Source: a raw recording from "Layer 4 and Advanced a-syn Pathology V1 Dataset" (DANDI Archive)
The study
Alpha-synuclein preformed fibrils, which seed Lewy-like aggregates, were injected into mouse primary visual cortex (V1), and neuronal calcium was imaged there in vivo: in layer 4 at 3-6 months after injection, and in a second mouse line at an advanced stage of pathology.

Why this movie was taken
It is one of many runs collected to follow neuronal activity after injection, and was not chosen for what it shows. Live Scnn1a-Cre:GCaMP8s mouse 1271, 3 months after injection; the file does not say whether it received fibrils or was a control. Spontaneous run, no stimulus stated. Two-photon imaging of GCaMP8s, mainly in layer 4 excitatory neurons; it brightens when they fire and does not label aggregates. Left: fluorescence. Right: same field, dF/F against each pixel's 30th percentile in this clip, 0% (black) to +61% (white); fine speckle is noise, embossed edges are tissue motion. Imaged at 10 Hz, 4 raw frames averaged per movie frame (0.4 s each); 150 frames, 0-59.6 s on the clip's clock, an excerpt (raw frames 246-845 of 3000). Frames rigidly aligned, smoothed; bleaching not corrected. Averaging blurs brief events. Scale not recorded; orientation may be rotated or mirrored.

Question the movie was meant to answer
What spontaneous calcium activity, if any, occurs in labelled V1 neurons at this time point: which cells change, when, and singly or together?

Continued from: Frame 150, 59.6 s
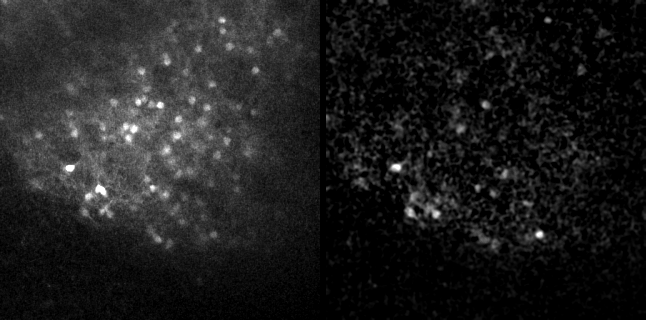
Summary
The labelled neurons, mainly layer 4 excitatory cells of V1, fire from ongoing thalamic and recurrent input, held in check by unlabelled inhibitory neurons. Spikes admit calcium, GCaMP8s brightens, and clearance dims it. Over the minute, a small, changing subset was active. At 0.0 s about ten somata were raised. The bottom-most soma stayed raised, with fluctuations, until about 14 s, and near quiet followed at 16.4 s. The same soma then fired again with two neighbours at the lower edge (18-23 s), followed by a lower-central soma (26-28 s) and an upper-right soma (29.2 s), before a deep lull at 33.6 s. From 43.6 s, neurons around the brightest soma were active while others fired separate bursts, and the clip ended with strong rises in a left-edge and a lower-right soma. Diffuse signal rose and fell repeatedly by about 4-7%, sometimes within 0.4 s, in step over the labelled patch and the dim tissue above it. The largest of these steps came without sideways movement or loss of sharpness, so neuropil input explains them better than a focus shift. A slow decline, probably largely bleaching, exaggerates early signals by about a tenth and understates late ones, and a tissue shift of just under one pixel at 3.2 s altered several somatic readings.

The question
The movie answers this partly. Spontaneous activity is clear: compact somata rise and fall at different times, singly or in small, loosely overlapping groups, without a population-wide burst. The frames at 0.0, 29.2, 50.4 and 59.6 s show different active subsets, and 16.4 s shows near quiet. The lower-central burst at 56.4-56.8 s, rising as diffuse signal fell, is especially convincing. Once local diffuse signal is removed, at most 13 of the 80 most changeable somata are active in one frame, no more than shuffled timing gives; the count still varies slightly more than chance, so any shared drive to the cell bodies is weak. Finer synchrony remains unresolved, because 0.4 s averages blur onset order. Spike rates are also uncertain. Increased spontaneous activity and synchrony have been reported in layer 2/3 of somatosensory cortex nine months after striatal fibril injection (PMC8643497), but one mouse of unknown treatment cannot show an effect of fibrils.

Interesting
1. Some neurons stay raised for many seconds: the bottom-most soma early, and the neighbour below the brightest soma from 43.6 s to about 56 s. The bottom-most one also fires again at 18-23 s. Repeated firing is likely; slow calcium clearance is possible. Cell-attached recording during imaging would separate firing from clearance.

2. Neurons around the brightest soma are active repeatedly late in the clip, with changing membership (43.6, 50.4, 52.8, 54.8, 59.6 s). Only the brightest soma and the cell beside it clearly rise and fall together (correlation about 0.7); the others do not, and a lower-central and a top-edge soma far apart are matched as closely (about 0.8). Across all pairs, correlation does not depend on distance, so I see no general local clustering. Correlations across all 3000 raw frames against time-shuffled traces would test whether these pairs are reliable; paired recordings could test connections.

3. Diffuse signal often changes with little somatic recruitment, as at 10.4 and 22.8 s. This could be arousal-linked input too weak to make most cells spike; neuropil in V1 is known to be spatially coherent and to depend on brain state (PMC5519560, layer 2/3). I have moderate confidence in a neuropil source and low confidence in the link to arousal. A calcium-insensitive red marker, with pupil and running records, would settle both.

